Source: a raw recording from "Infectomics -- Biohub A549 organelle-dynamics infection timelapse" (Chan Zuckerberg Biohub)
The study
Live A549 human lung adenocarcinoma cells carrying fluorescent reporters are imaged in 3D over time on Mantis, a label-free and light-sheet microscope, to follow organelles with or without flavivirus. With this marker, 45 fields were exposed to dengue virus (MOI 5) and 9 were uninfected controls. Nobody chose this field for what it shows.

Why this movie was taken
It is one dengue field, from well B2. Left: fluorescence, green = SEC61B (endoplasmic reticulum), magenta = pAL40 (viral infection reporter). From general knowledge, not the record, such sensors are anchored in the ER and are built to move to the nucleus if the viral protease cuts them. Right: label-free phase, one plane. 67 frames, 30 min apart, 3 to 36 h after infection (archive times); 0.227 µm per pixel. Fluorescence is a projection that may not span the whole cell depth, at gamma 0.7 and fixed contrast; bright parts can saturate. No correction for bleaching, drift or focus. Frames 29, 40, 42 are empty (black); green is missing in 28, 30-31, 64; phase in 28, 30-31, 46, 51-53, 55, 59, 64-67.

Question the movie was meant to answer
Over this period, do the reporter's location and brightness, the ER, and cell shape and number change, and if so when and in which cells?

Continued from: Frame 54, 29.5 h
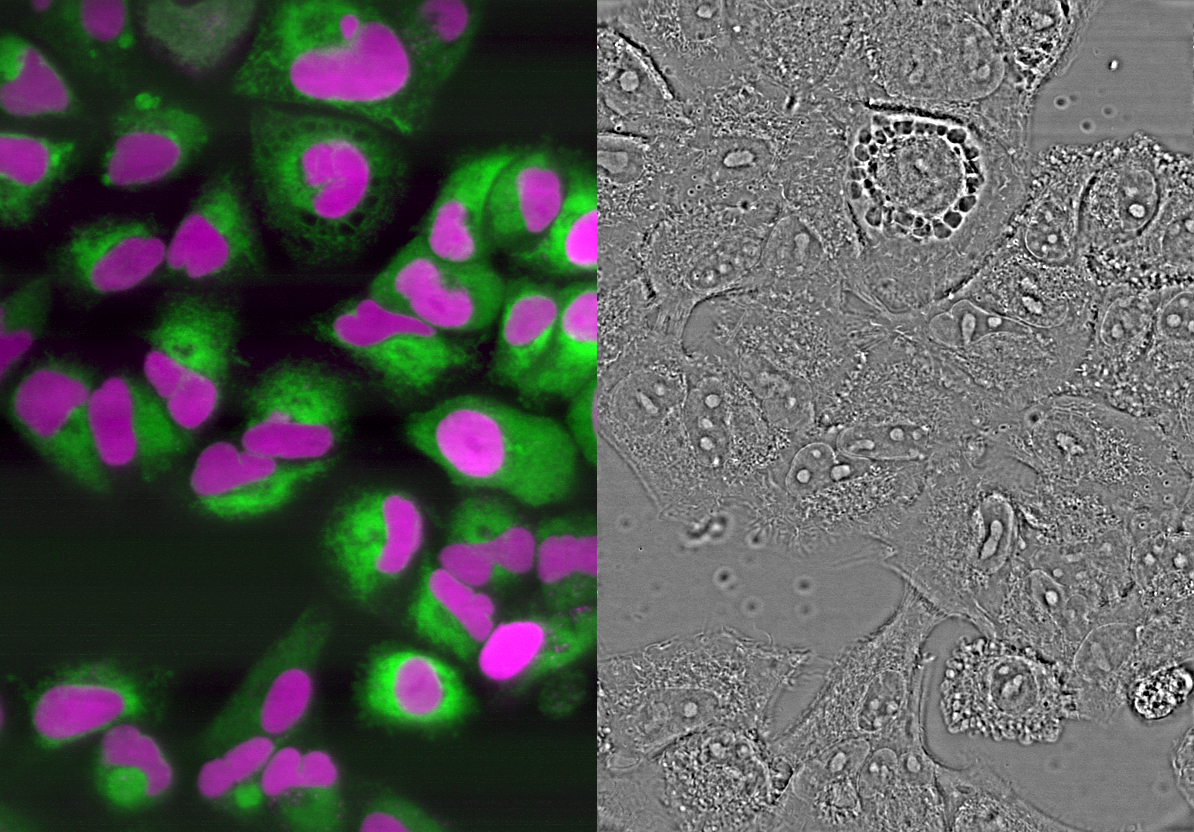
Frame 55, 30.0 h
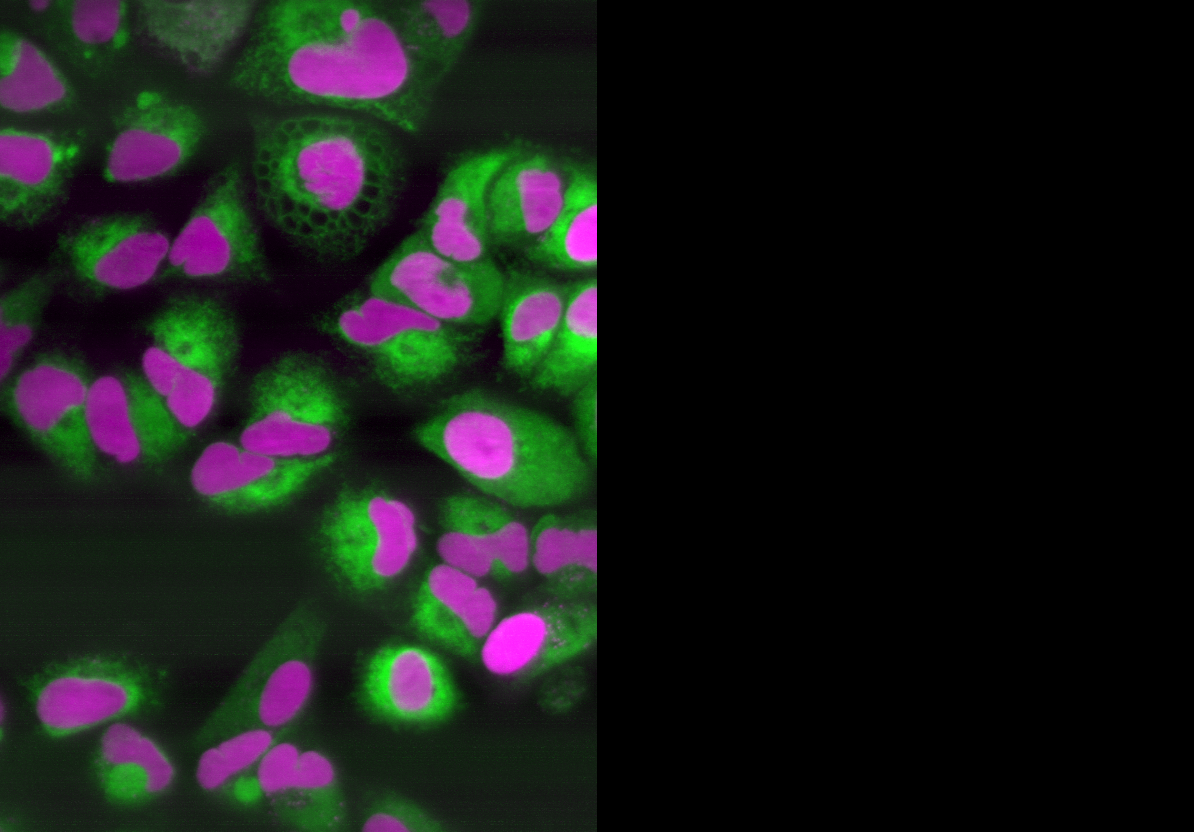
The large upper cell is becoming heavily vacuolated rather than simply re-spreading. Its single ring of vacuoles at 29.5 h is now a honeycomb several vacuoles deep, with SEC61B-bearing ER pressed into the thin walls between them, and the cell's ER ends at a compact oval edge instead of the wide polygonal one. So many vacuoles throughout the outer cytoplasm weaken my idea that an advancing lamella trapped fluid, and favour swelling of internal compartments. In other cells Zika virus can drive extensive vacuolation from ER (PMC6971992), but swollen endosomes would look similar here. This is the most extensive case so far, but not the first: lower-left and top-edge cells held vacuoles earlier, and the lower-left one cleared without dying.

Its nucleus is rounder than at 29.5 h, with little change in size, and it still holds reporter, so its envelope remains closed to that fragment.

The lower strong responder draws its ER into a tighter oval. Elsewhere nuclei stay filled, with no clear division or new death.

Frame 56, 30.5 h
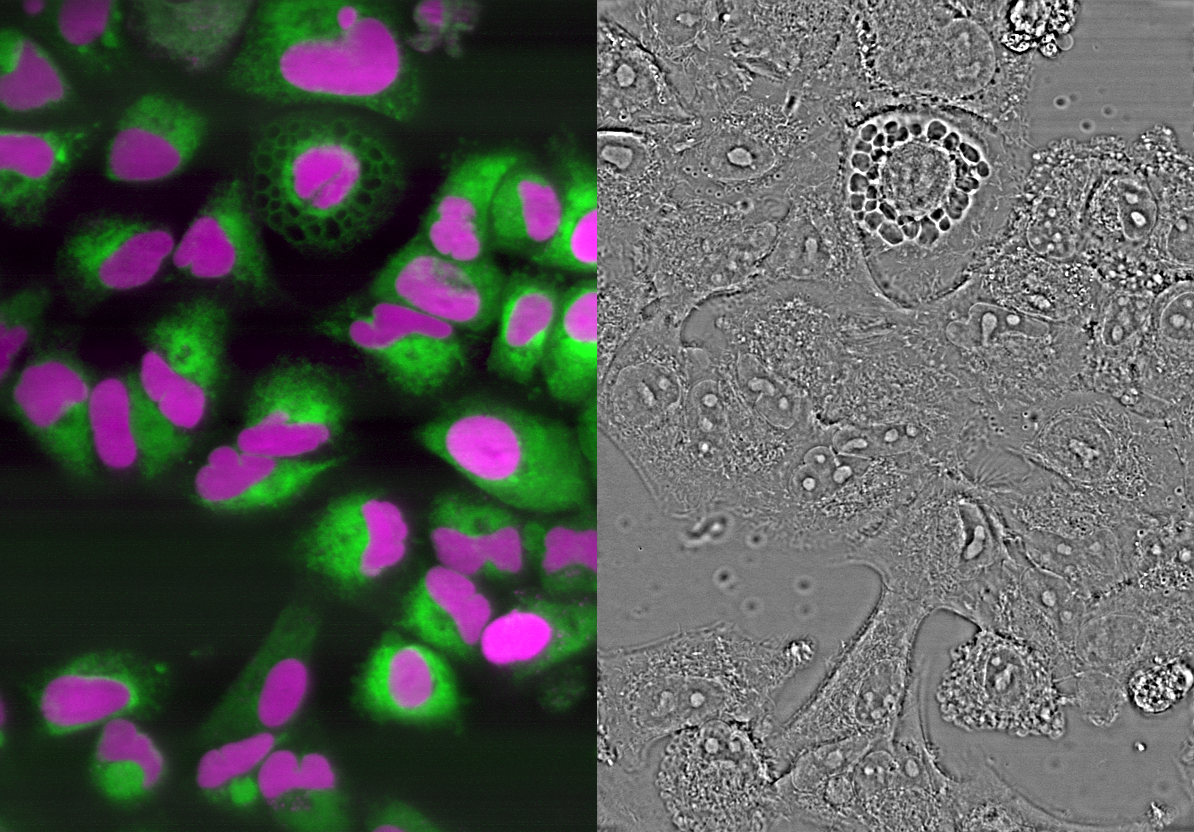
A second cell is dying, and it does so quickly. At 30 h the cell at the top edge, beside the large cell with the budded nucleus, still had a smooth, reporter-filled nucleus within spread ER. Now its reporter lies in irregular clumps, most SEC61B signal is gone, and phase shows a cluster of refractile, blebbed fragments. This resembles the collapse at 22 h and favours apoptosis over mitosis, although the trigger could still be infection, stress or chance. The cell had held peripheral vacuoles at 26 to 27.5 h, but the lower-left cell had vacuoles too and survived, so vacuolation does not by itself decide the fate. Its nucleus was not among the brightest, so reporter release again fails to single out the cell that dies.

The honeycombed upper cell survives with larger, clearer vacuoles, perhaps through fusion or further swelling. Phase shows smooth lamella reaching beyond its ER, so the compact oval edge marked ER withdrawal rather than the cell border. Its nucleus again carries a deep furrow, but reporter remains inside. Elsewhere nuclei stay filled.

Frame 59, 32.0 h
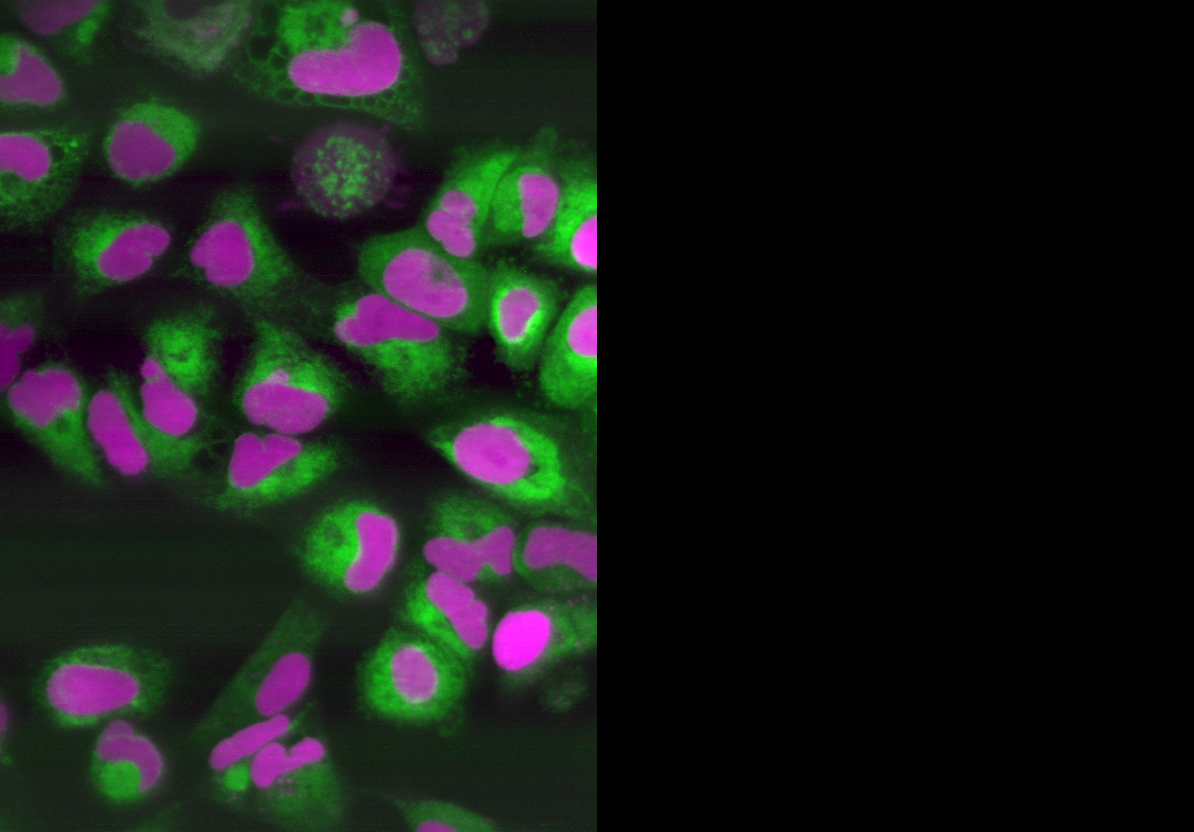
The first honeycombed cell has probably entered mitosis. By 31 h it has rounded on radiating retraction fibres, and its nuclear pool has spread to a smooth cell border within half an hour while SEC61B rings a central clearing and vacuoles still fill the periphery. By 31.5 h the body is smaller with fewer vacuoles; at 32 h SEC61B lies in granular clusters across its centre and the reporter is a faint, even haze. The rounding, even spread and intact outline match earlier dividers, whereas the two dying cells broke their reporter into clumps. The late ER clusters over the centre differ from the cleared chromosome regions of earlier dividers, so ER fragmentation before death is not excluded; two daughters would settle it.

Vacuolation is also spreading. The large budded-nucleus cell above gains a vacuole ring by 31 h, with SEC61B strands around dark spaces by 32 h, and clear spaces open in or between island cells and at the left edge. Late infection or cumulative stress could cause this. Those cells' nuclei stay filled, so vacuolation has not opened their envelopes.

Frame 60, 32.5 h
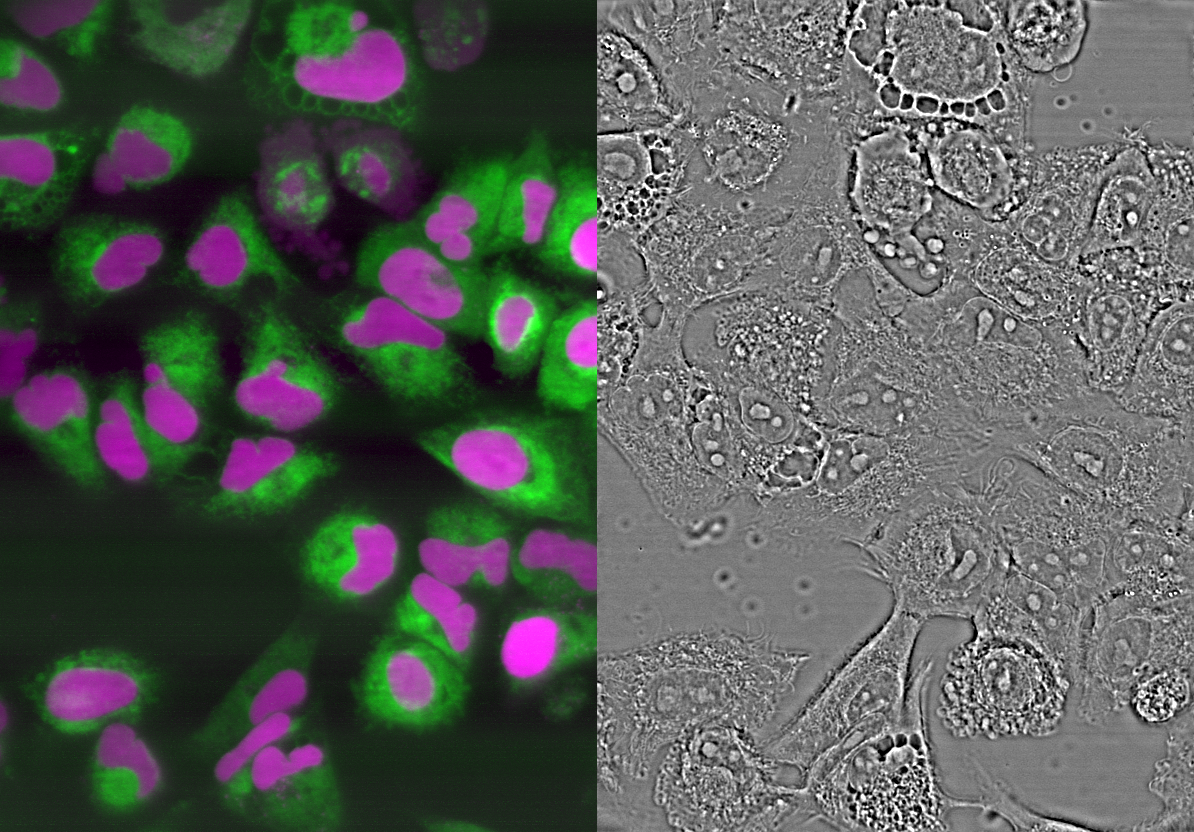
The honeycombed cell has divided, which settles the fate left open at 32 h. Where one round body lay, two touching cells now sit, each with SEC61B gathered around a compact patch of reporter, as expected when ER rebuilds envelopes around separated chromosomes and import begins. Much reporter is still diffuse, so refilling is incomplete. Daughters appear about 1.5 h after the nuclear pool was lost at 31 h, so that loss was mitotic envelope opening, not leakage caused by vacuolation.

Reporter-bearing, SEC61B-poor blebs cluster below one daughter, like the polar blebs of an earlier division. Neither daughter shows the parent's honeycomb in phase, so the swelling was at least partly reversible, though whether the pair survives is open.

Vacuolation persists elsewhere: the budded-nucleus cell has a vacuole ring, a left-edge cell and a cell near the bottom edge are packed with vacuoles, and large clear spaces lie among the lower-island cells. Nuclei in these cells remain filled, so vacuolation does not yet predict death.

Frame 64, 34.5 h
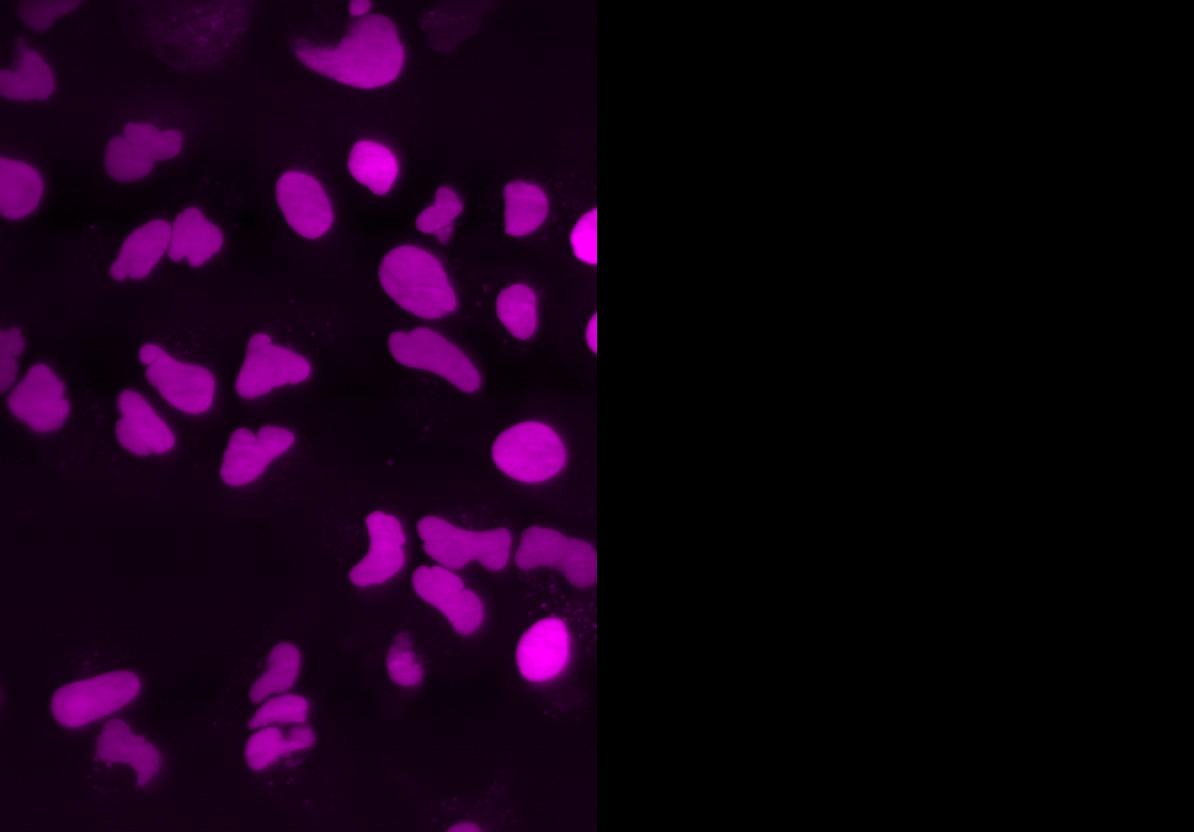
The division is succeeding: both daughters of the vacuolated cell rebuild working nuclei. By 33 h each has concentrated the diffuse reporter in one compact nucleus ringed by SEC61B, and the blebs below are gone. The left daughter's nucleus then enlarges while its sister's stays smaller and brighter, perhaps because its reporter is more concentrated.

Vacuolation turns over rather than ending. The left-edge cell's packed vacuoles have largely cleared by 33.5 h, and the budded-nucleus cell's ring has mostly broken up by 34 h, so swelling can subside without mitosis, perhaps by fusion, emptying or resorption of fluid. Yet the bottom-edge cell stays packed to 34 h, and an upper-left cell and an upper-right cell newly fill with vacuoles at 33 to 34 h. Their nuclei stay filled, so vacuolation is not a one-way path to death in every cell.

One heavily blebbed lower cell now looks threatened. Its rounded nucleus, intact at 34 h, appears abruptly smaller and uneven at 34.5 h. Nuclear condensation before death is possible, but so are folding or a shift in imaging depth; without SEC61B or phase, its fate is open. Other nuclei remain filled, though many change shape.

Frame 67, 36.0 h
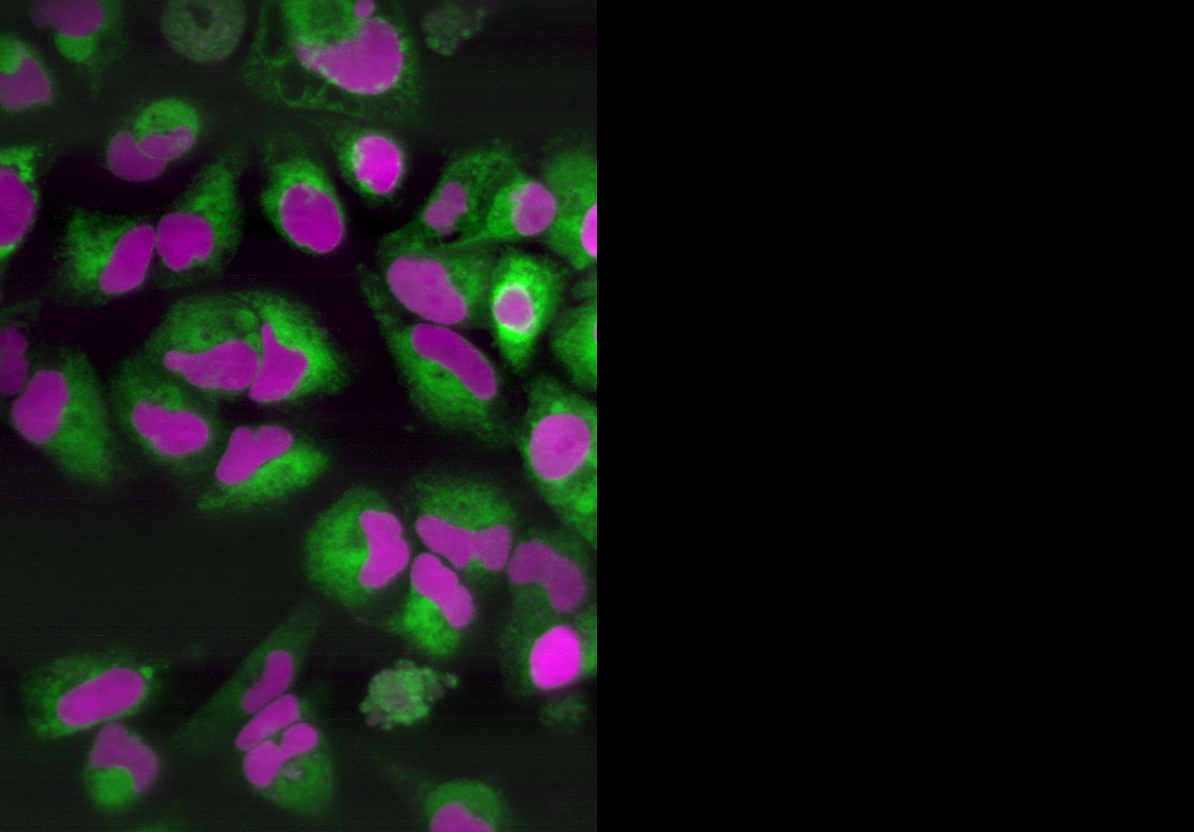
The blebbed lower cell has died, settling the fate I left open at 34.5 h. By 35 h its filled nucleus is reduced to a faint reporter patch in a round, granular body; by 35.5 h that patch is largely gone, and by 36 h it is a cluster of weakly SEC61B-positive blebs. Nuclear shrinkage before fragmentation favours apoptosis, though infection need not be the trigger.

A large, pale cell at the top edge, with diffuse rather than nuclear reporter, contracts to a smaller round body with a ring-like centre by 36 h. Its weak signals suggest dying, but mitosis is not excluded.

Both daughters of the vacuolated cell keep filled nuclei within spread ER. The budded-nucleus cell still has SEC61B strands around dark spaces, so its vacuolation has not fully resolved.

Most cells end with reporter-filled nuclei and ER gathered to one side, yet attached. Nuclei in uninfected wells still hold less reporter than their cytoplasm at 36 h, so this is probably widespread viral protease activity, with only scattered death.

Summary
Dengue makes its proteins and copies its RNA on ER membranes. pAL40 is probably tethered there until viral protease frees a fragment that enters the nucleus. At 3 h the reporter lay in ER-like mesh and puncta, with dark nuclei. By 7.5 h a few nuclei, led by two sister cells of the central island, had begun to fill; a subset was clearly filled by 11 h and nearly all by 15 h. Release then stayed near a plateau to about 27 h. The brightest nuclei dimmed by about two-fifths by 36 h, partly through a signal drop at 33.5 h that uninfected wells share.

Cells kept dividing: the envelope opened, the fragment spread through the cell, and daughters re-imported it, often within an hour. Divisions were frequent to about 21 h, then fewer, the last clear one at 31-32.5 h. The field changed from separated islands to a more crowded layer.

From 24 h cell shape changed more and several cells vacuolated, often transiently; one formed a honeycomb from 29.5 h and then divided. Three cells clearly died, at 22, 30.5 and 34.5-36 h. The last was probably the lower responder whose ER had tightened by 30 h.

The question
Largely answered for the reporter. Its location and brightness clearly change: nuclei hold about half the reporter level of their cytoplasm at 3 h, and nearly all are filled by 15-16.5 h, at about five times the cytoplasm. In two fields of an uninfected well the typical nucleus stays at about 0.4 to 0.7 through 36 h, and a second dengue well fills over similar hours, so basal cleavage, crowding and imaging do not explain the release. The timing fits an ER-anchored dengue sensor in other cells, which starts at about 8 h and is half-maximal near 14 h (PMC9640912). A pale top-edge cell with diffuse reporter is a late exception. The ER goes from spread mesh to denser perinuclear patches from 15 h, while in the control fields it stays or becomes more even. Individual caps came and went, so the change looks infection-associated, but what the membranes are is unproven. Nuclei roughly double in number between 3 and 36 h through division and probably some migration. Blebbing, vacuolation and scattered deaths come later.

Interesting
1. Cells with released reporter still divide (12.5-23 h and 31-32.5 h). Viral protease activity does not necessarily block the cycle. I am confident of the divisions and fairly confident that these cells were infected. One control field still shows repeated mitoses to 35 h, so the late fall here could be an effect of infection, but one field each cannot show it. Scoring divisions across all fields, then staining the same cells for NS3 or dsRNA, would test this.

2. Vacuolation was recurrent and often reversible. A lower-left cell (24-25 h) and a left-edge cell (31.5-33 h) cleared without dividing, and the upper cell's honeycomb (29.5-31 h) was not evident in its daughters; a top-edge cell with vacuoles at 26-27.5 h died at 30.5 h. A second dengue well vacuolated too, while sampled frames of two control fields showed at most small vacuoles. This could be a recoverable ER or endosome stress response. I am unsure of the compartment. An ER-lumen marker with an endosome marker, or electron microscopy, would identify it.

3. Compact, smooth ER masses sit against indented nuclei in lower-left cells from about 21 h to 36 h. They could be replication-associated membrane, SEC61B-rich aggregates or ordinary ER crowding that presses on the nucleus. In other cells perinuclear ER signal rises with dengue infection (PMC9640912). Confidence is low, since lobed nuclei existed at 3 h. Correlative electron microscopy with dsRNA staining, compared with controls, would discriminate.

